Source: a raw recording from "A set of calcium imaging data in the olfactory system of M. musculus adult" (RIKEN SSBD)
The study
A collection of in vivo two-photon GCaMP recordings from the adult mouse olfactory system (sensory neuron cell bodies, their axon terminals in olfactory bulb glomeruli, and mitral/tufted cells), made to compare activity during nasal airflow and during odors at several dilutions.

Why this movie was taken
It is one of a series of repeated trials at different airflow rates in the same field; this is field posterior1, rate 300 (probably mL/min), trial 3. It shows olfactory sensory neuron axon terminals in glomeruli. GCaMP (variant and mouse line not recorded) brightens when calcium rises. Both panels show the same 509 x 509 µm field, 1.99 µm per pixel. Left: fluorescence, fixed contrast, gamma 0.8, lightly smoothed. Right: dF/F against the mean of 0-9 s (4 µm blur, detector offset not subtracted): black no change, red +12%, yellow +32%, white +60% or more, blue -10%, cyan -20%. There are 104 frames, 0.429 s apart, covering 0.0-44.2 s of a 45 s recording, as a 3-frame running mean. Airflow times are not recorded; onset near 13 s is inferred from sampled trials of the series. Motion and bleaching are not corrected. Single sniffs cannot be resolved, and fast flicker or banding may be aliasing.

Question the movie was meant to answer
Does nasal airflow at this rate change calcium in the sensory axon terminals, and if so in which glomeruli, when and in which direction?

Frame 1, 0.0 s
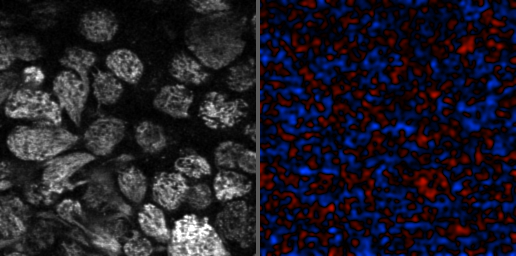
The sensory axons of the mouse nose end here in the olfactory bulb, where they gather into roughly thirty or more glomeruli. From other work, each glomerulus collects axons from neurons expressing the same odorant receptor, so each one reports the activity of one receptor type. Tapered, streaky profiles are probably axon bundles fanning into their targets. The mottled interiors fit labelled terminals interleaved with unlabelled mitral, tufted and periglomerular dendrites, and the dark gaps between glomeruli probably hold juxtaglomerular cell bodies, glia and vessels.

When spikes reach these terminals, voltage-gated calcium channels open, calcium triggers glutamate release, and GCaMP brightens. Many sensory neurons also respond to mechanical force in other studies, probably through the same cAMP cascade that odorants use, so airflow alone could drive some glomeruli. It could also lower calcium in others, for instance by carrying away ambient odor or through GABA-B and dopamine D2 presynaptic inhibition.

The terminals are now in their pre-airflow state. Their dF/F is a fine mixture of small rises and falls that follows no glomerular outline, as expected from detector noise, so no glomerulus is clearly active. Glomeruli differ widely in resting brightness, but GCaMP expression and axon density could cause that as much as resting calcium.

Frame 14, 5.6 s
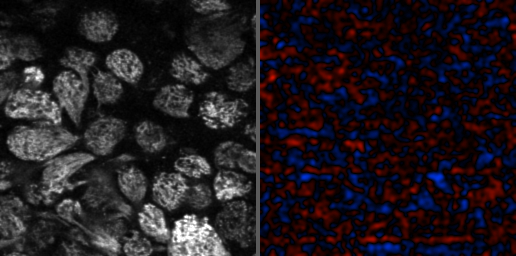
The sensory terminals stay near their resting calcium level, and no glomerulus begins a sustained response before the inferred airflow onset. The glomeruli keep their resting brightness and texture. Their dF/F drifts weakly up around 1.7-2.6 s, down near 3.9 s, then mixes again, in patches and horizontal bands that cross glomeruli and the gaps between them. Terminals carrying different receptors would be unlikely to change together along scan lines, so noise from scanning and detection is more likely than patterned sensory input. The tissue moves sideways by less than about 0.1 µm, so lateral brain movement is an unlikely source.

One possible exception qualifies the earlier note: a patch where two adjoining glomeruli meet is slightly above its mean from 0 to 1.7 s and slightly below it from 3.9 to 5.6 s. This could be a small decline in spontaneous firing or ambient odor drive, but a drift of a few percent is no larger than the ordinary fluctuation of the other glomeruli. Any later airflow response will need to exceed these fluctuations, persist and fill a glomerular outline.

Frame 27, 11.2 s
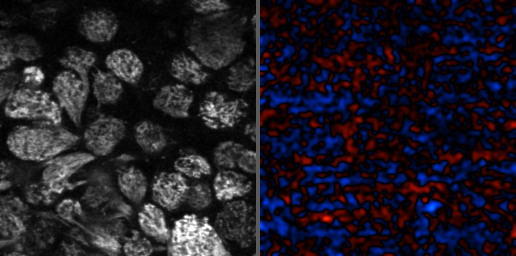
The sensory terminals remain near resting calcium up to 11.2 s, and none starts a sustained response before the inferred airflow onset. Every glomerulus keeps its brightness and texture, while dF/F still changes sign within about a second in bands that run across glomeruli and gaps alike.

The nearest thing to a glomerular signal is a dip in the large teardrop-shaped glomerulus. It is banded at 8.6 s, averages only about 4-5% across the profile at 9.4 s, and is gone by 10.3 s. A brief lull in spontaneous firing of that one receptor population could do this, but neighbouring tissue dips too, so a change this small and short is more likely noise.

The small decrease near the two adjoining glomeruli noted earlier changes position and, at 10.3-11.2 s, sits at a glomerular edge. A wandering dip of this kind does not fit falling calcium in one terminal population, and the tissue has moved sideways by only about 0.1 µm. Fluorescence across the field falls by about 1% after 9 s, which may reflect mild bleaching.

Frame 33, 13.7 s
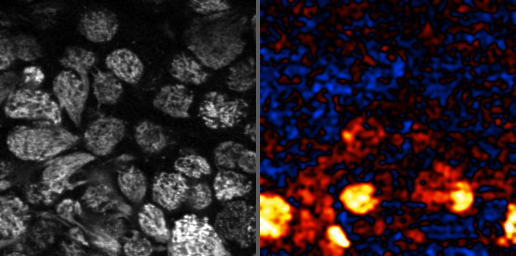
Airflow input has probably reached the bulb: a subset of sensory terminals now takes up calcium quickly. At 12.9 s no glomerulus clearly stands out, at 13.3 s about five focal sites rise together, and by 13.7 s most exceed +32%, with parts of some near +60%. Unlike the earlier bands, these rises persist, grow and mostly fill glomerular outlines. The three-frame average blurs the onset, so the true rise may be more abrupt.

The strongest responders include the dim glomerulus among the axon bundles, a neighbour cut by the field edge, a small compact site between them, and the dim partner of a mottled pair. A rounder glomerulus nearby rises weakly and later, and so does tissue around the bundles, perhaps through passing axons or out-of-focus light.

Near-synchronous recruitment fits a shared nasal stimulus driving spikes in certain receptor populations, through mechanosensitivity or trace odor in the air. Most glomeruli, including the brightest, show no clear response, so resting brightness does not predict sensitivity. Their slight negative values are no larger than before, so suppression is not established.

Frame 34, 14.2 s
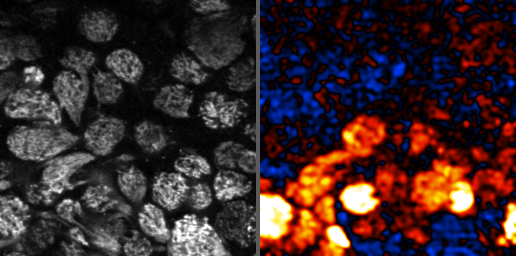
The airflow response is growing and recruiting more glomeruli, so calcium is still entering terminals faster than it is cleared. The early strong responders now reach or exceed +60% across nearly their whole profiles, where the scale saturates and hides further growth.

A second group follows more weakly, at roughly +15-40%. The rounder glomerulus fills its outline, the mottled partner of the early dim one rises, and so do small glomeruli beside the bundles. The streaky, tapered glomerulus now responds along its own shape out to its tip, which favours calcium in its own axons and terminals over the out-of-focus light I suggested earlier. Less sensitive receptor populations, or later spike recruitment, could explain this group; a common onset with shallower slopes would look similar.

Active glomeruli cluster in one half of the field, perhaps reflecting shared nasal input zones. The brightest glomerulus stays near or slightly below baseline, so suppression remains unproven.

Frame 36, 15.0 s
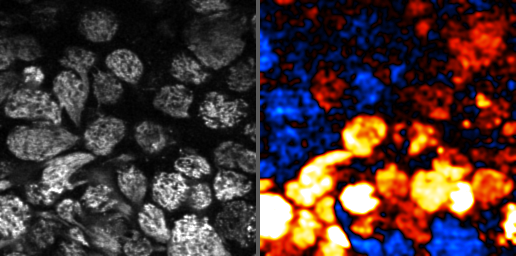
The airflow response is still spreading, but the fastest sites are already levelling off while slower ones climb. The rounder glomerulus, the streaky tapered one and the mottled partner rise steadily from roughly +15-20% to above +30%, so calcium entry there still exceeds clearance. The compact site among the bundles and a strong responder cut by the opposite field edge gain nothing more after 14.6 s beneath the saturated scale, so entry and clearance already balance there.

A weaker group emerges by 14.6 s and strengthens by 15.0 s. The large dim glomerulus far from the bundles reaches about +10-15% across much of its profile, and two others rise faintly. Activity is therefore less confined to one half of the field than I suggested. This graded order fits receptor populations with different sensitivities, though weak responses also take longer to clear the noise. Small hot spots within one coarse, mottled glomerulus may mark a subset of active axons or passing fibres.

The brightest glomerulus now holds a decrease of around 8-10% that fills much of its outline. A glomerulus cut by the field edge on the teardrop's side and a dim one near it dip as well. These decreases form in under 2 s while unresponsive glomeruli hold steady, too fast and too selective for bleaching, and the tissue shifts sideways by only about 0.2 µm. Suppression is therefore likely, perhaps through presynaptic inhibition or lost tonic drive.

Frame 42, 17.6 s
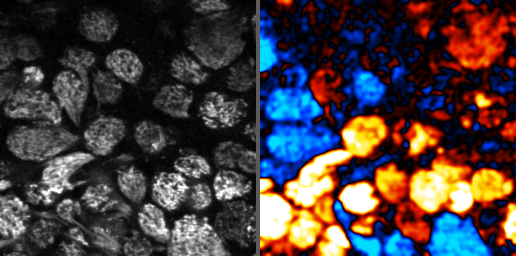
Airflow now drives the sensory terminals in two opposite directions, with calcium high in one set of glomeruli and falling in another. The decreases deepen steadily from about -10% toward -15 to -20% and sharpen into glomerular outlines: the large teardrop, its blocky neighbour, the brightest glomerulus, the one cut by the field edge and several others. A drop-shaped glomerulus between two of them stays near +6-8% down to its tapered end. Bleaching or a shared focus shift would hardly produce opposite changes in neighbours, which strengthens the case for suppression.

A fall below rest implies these terminals had tonic calcium entry. In awake mice, resting glomerular calcium depends partly on spontaneous and airflow-driven spiking of sensory neurons and only slightly on ambient odor [PMC13116878]. Reduced spontaneous firing or presynaptic inhibition is therefore at least as plausible here as odor washout.

The excited glomeruli diverge. The streaky and mottled ones level off, while one near the field edge and a small profile beside the streaky one still climb. Beneath the saturated scale the early strong responders already lose calcium: the compact site has given up about a fifth of its peak rise, and the early dim partner about a sixth. Adaptation of the sensory neurons could do this; in odor studies such adaptation is mostly peripheral [PMC4585128]. One faint earlier rise has fallen back to baseline.

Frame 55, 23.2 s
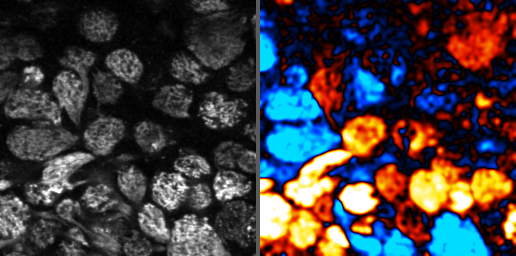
The airflow response has settled into a sustained two-way state, with excited terminals adapting to different degrees and suppressed ones holding low calcium. The teardrop, its blocky neighbour and the brightest glomerulus reach about -20%, where the scale saturates, and a dimmer glomerulus beside the drop-shaped one nears that level. Most of this fall was complete by about 20 s, with a time constant near 2-3 s. Tonic drive may therefore have dropped soon after onset, with calcium clearance and GCaMP unbinding setting much of the pace.

Saturation hides how unequally the excited terminals adapt. Since about 15 s the compact site and the early dim partner have lost roughly 40% of their peak rise and the rounder glomerulus about a third. The strong dim one among the bundles has lost less than a fifth, and the large dim one far from the bundles almost nothing. Unresponsive glomeruli change by only about 1%, so bleaching cannot explain these losses; adaptation that differs among receptor populations can.

One glomerulus beside the coarse, mottled one is biphasic: its faint rise near 15 s has become a decrease of about 5%. The drop-shaped glomerulus instead fills in to about +10%, beside suppressed neighbours, which argues against one uniform inhibitory or optical effect. A glomerulus next to the rounder one keeps a narrow negative strip inside its rise, from unequal axon activity or slight tissue shift.

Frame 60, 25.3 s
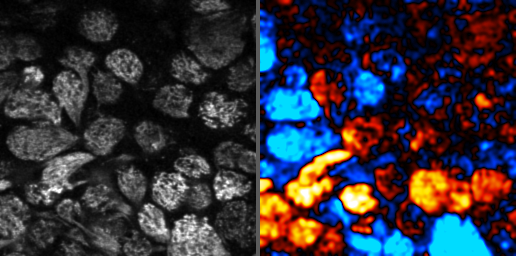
The airflow drive has probably just ended, so the excited terminals now clear calcium faster than it enters. They change little until 23.2 s, then from about 23.6-24.0 s many decline together. The compact site among the axon bundles drops fastest, from near saturation to about +10%, while the rounder glomerulus falls from about +25% to about +10% and the large dim one nearly reaches baseline. Such a shared turn across receptor populations, about 10 s after onset, points to loss of a common stimulus on top of the slower, population-specific adaptation, and is too abrupt for bleaching.

The streaky glomerulus and the strong one among the bundles still average above +30%. Calcium extrusion and GCaMP unbinding would produce this gradual decay, with lingering drive possible.

Most suppressed glomeruli do not rebound on this timescale: the brightest stays saturated and the teardrop eases only patchily, while the one cut by the field edge begins to ease. Their tonic drive probably recovers slowly. Fast inhibition tied to the excited terminals fits less well, but dopamine release from short-axon cells can last tens of seconds in other work [PMC7304284], so slower presynaptic inhibition remains possible.

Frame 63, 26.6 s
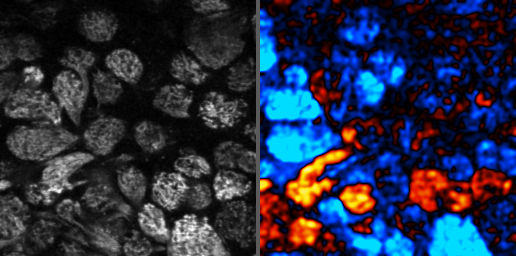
The excited terminals keep clearing calcium, consistent with lost airflow drive, and their responses shrink together across receptor populations. The strong dim glomerulus among the axon bundles falls from about +40% to +20-25%, and the mottled glomerulus of the early pair from about +26% to +11%. The streaky glomerulus loses proportionally less, from about +35% to +23% on average, perhaps because of lingering drive or slower clearance. Weak responders reach baseline first: the drop-shaped glomerulus keeps only fragments of its rise, and the large dim one fades into noise. This steady fall over more than a second probably combines calcium extrusion with GCaMP unbinding.

Part of the fall is not specific to the response. Unresponsive glomeruli dip together by several percent between 25.3 and 26.6 s, with no sideways movement. That is too fast for bleaching, so a small focus shift or a change in light absorption by blood is more likely.

The suppressed terminals appear stalled near -20%, and the teardrop fills with that level again. Because they hold steady while unresponsive glomeruli dip, they have eased relative to those glomeruli, so the field-wide dip may be hiding the start of their recovery.

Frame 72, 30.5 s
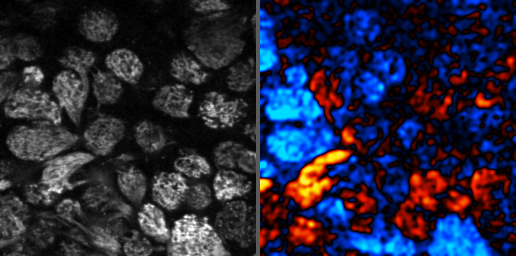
The suppressed terminals are regaining calcium while the excited ones keep losing it, so both groups are returning toward rest about 6 s after the inferred end of airflow. The teardrop, its blocky neighbour and the brightest glomerulus ease from saturation to roughly -14 to -16%, and the dim one beside the drop-shaped glomerulus to about -9%. The field-wide dip reverses by about 28 s, so it was not bleaching. Recovery continues beyond it, which fits lost tonic drive slowly returning as spontaneous firing resumes or inhibition wears off.

Excited terminals decay unequally. The strong dim glomerulus among the bundles falls to about +5-10%. The streaky one has stopped falling and holds near +24% on average, above +30% in parts, too long for GCaMP unbinding alone and more consistent with lingering drive.

The biphasic glomerulus beside the coarse, mottled one crosses from about -4% to +4% at 27.5-28.3 s. Sideways movement over this interval is below 0.1 µm and unresponsive glomeruli stay slightly negative, so rebound firing after airflow is plausible there. The drop-shaped glomerulus and the bright oval beside the brightest one also refill to about +5%, but mostly as the field-wide dip ends.

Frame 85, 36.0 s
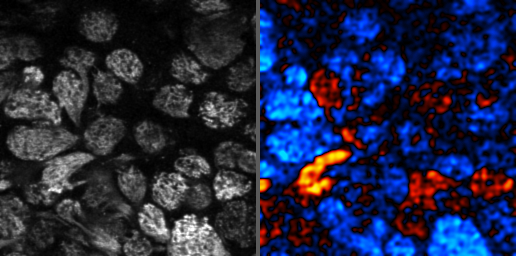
The olfactory sensory terminals are returning toward rest slowly and incompletely, about 12 s after the inferred end of airflow. The teardrop and its blocky neighbour ease from about -14 to -16% to roughly -11 to -13%, while the brightest glomerulus stays near -14%. The dim one beside the drop-shaped glomerulus reaches about -4%. Unresponsive glomeruli have themselves drifted several percent below rest, probably through bleaching or focus drift, so that dim one has essentially recovered and the others are closer to rest than they look. This supports slowly returning tonic drive.

Excited terminals separate further. The strong glomerulus among the bundles and the dim partner of the mottled pair fade to baseline, while the mottled partner holds near +8% until about 35 s before weakening. The streaky glomerulus barely declines, averaging just over +20% with parts above +30%, so its axons are probably still firing, perhaps through prolonged transduction or lingering odor in the mucus.

The drop-shaped glomerulus keeps its weak rise, which makes a real change more likely there, and the biphasic one stays slightly positive. A small oval above the mottled pair gradually dips to about -8%, little more than the shared drift, so delayed suppression is not needed to explain it.

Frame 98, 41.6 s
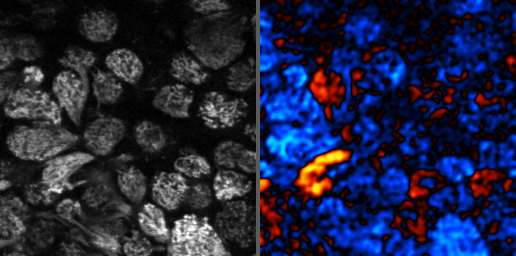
The sensory terminals are clearing the last of the airflow response, and which glomeruli stay active now depends on receptor population. The mottled glomerulus of the early pair and the one near the field edge hold roughly +5-6% on average until about 38-39 s, then fall to partial rims and fragments by 41.6 s, so the weakening I noted near 35 s was not yet a lasting decline. The dim partner slips slightly below baseline, no further than unresponsive glomeruli, so a shared bleaching or focus offset is enough to explain it.

The streaky glomerulus still averages about +20%, with parts above +30%, roughly 18 s after the inferred end of airflow, so continued firing remains likelier than slow clearance. The drop-shaped glomerulus also keeps its weak rise, while the bright oval's fades.

The suppressed terminals recover at different speeds. The blocky glomerulus, the one cut by the field edge and the profiles between the brightest glomerulus and the axon bundles keep easing toward -6 to -10%, whereas the teardrop and the brightest only fluctuate near -11 to -13%. About a third to a half of that remaining deficit is shared by unresponsive glomeruli, and the rest fits incompletely restored tonic drive.

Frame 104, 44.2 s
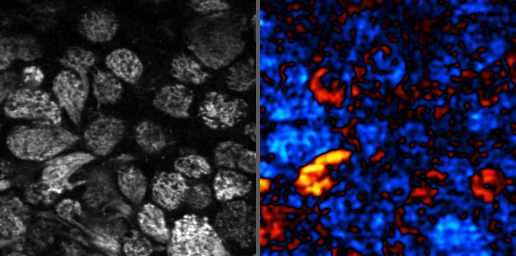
The sensory terminals end the recording close to rest but not fully recovered, about 20 s after the inferred end of airflow. The streaky glomerulus still averages just over +20%, with parts above +30%, so its axons probably keep firing. The glomerulus near the field edge refills weakly to about +5% by 43.8-44.2 s, while the mottled glomerulus ends near baseline. The drop-shaped glomerulus loses its core from 42.5 s and keeps a crescent. The tissue has scarcely moved sideways since 36 s, so its weak rise may be fading into noise rather than shifting.

The suppressed terminals end in different states. The dim one beside the drop-shaped glomerulus and the profiles beside the brightest are back within a few percent of rest, and the one cut by the field edge has eased to about -7%. The teardrop and the brightest glomerulus stay near -11%, beyond the few percent by which unresponsive glomeruli have drifted down, so some tonic drive may still be missing. The dim partner and the small oval above it stay slightly negative, as unresponsive glomeruli do, so they need no further explanation.

In this trial, airflow therefore probably excited some receptor populations and suppressed others, with very different recovery times.

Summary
Olfactory sensory axons converge by receptor type onto glomeruli, where spikes open calcium channels, calcium triggers glutamate release, and GCaMP reports the calcium. The terminals stayed near rest until about 13 s, fluctuating without regard to glomerular outlines. At 13.3 s about five sites rose together, and by 13.7 s most exceeded +32%. Weaker glomeruli joined by about 15 s, while others lost calcium with a time constant near 2-3 s and levelled off near -20% or beyond by about 20 s. The strongest early responders peaked near 15 s, and some had lost about 40% of their rise by 23 s, probably through adaptation. Airflow therefore probably drove some receptor populations and removed tonic drive from others, through reduced spontaneous firing, ambient odor washout or presynaptic inhibition.

From 23.6-24.0 s many excited terminals declined together, suggesting that airflow ended. Their calcium decayed over seconds. Suppressed terminals began recovering within about 2-3 s, partly masked by a brief field-wide dip near 26.6 s, and continued at different speeds. By 44.2 s most excited glomeruli were near rest, but the streaky one still averaged just over +20%. The teardrop and brightest glomeruli remained near -11%, part of it a drift shared with unresponsive glomeruli.

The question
Yes, with limits. Calcium changes in both directions, glomerulus by glomerulus. Rises begin at 13.3-13.7 s in the dim glomerulus among the axon bundles, the dim partner of the mottled pair and a few others, then spread to the rounder, streaky and mottled glomeruli; most persist, with adaptation, to 23.2 s. Decreases in the teardrop, its blocky neighbour, the brightest glomerulus and several others appear by about 15 s and are clear at 17.6-23.2 s. Sideways tissue movement stays near 0.6 µm or less, and unresponsive glomeruli barely change during airflow, so motion or bleaching cannot explain this pattern. Three further trials of the same field at this rate reproduce the map and its timing almost exactly. In one trial at rate 50 the same early sites rise at the same time, but fall back to rest or below by about 20 s, so the sustained excitation depends on rate. That trial drifts by about 10% before onset, so its small decreases are uncertain. Airflow timing is still inferred, and mechanical and odor drive cannot be separated. The percentages underestimate changes in dim glomeruli because the detector offset was not subtracted.

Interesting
1. The streaky glomerulus, and a small profile at the field edge beside it, stay raised about 20 s after the inferred offset, while others decay. This persistence recurs in the other three trials at this rate but not in the trial at rate 50. Their axons may keep firing through prolonged transduction or retained odor; the cause is uncertain. Longer recordings, odor-filtered air and brief electrical stimulation of the axons would separate firing from slow clearance.

2. The drop-shaped glomerulus holds a weak rise between suppressed neighbours in all four trials at this rate, yet falls below its pre-onset level in the trial at rate 50. A biphasic glomerulus rises, falls below rest during airflow, then climbs again afterward. Direction may therefore depend on receptor population and flow rate rather than on a local inhibitory field. Graded flow rates with GABA-B and D2 blockers would test it.

3. Several strongly suppressed glomeruli are bright at rest, and some of the earliest responders are dim, but across the field this tendency is weak. Bright ones may have high tonic calcium, leaving more to lose. In awake mice, resting glomerular calcium owes more to sensory spiking and cholinergic input than to ambient odor [PMC13116878]. A calcium-insensitive reference label, with airflow tested in odor-free air, would help.

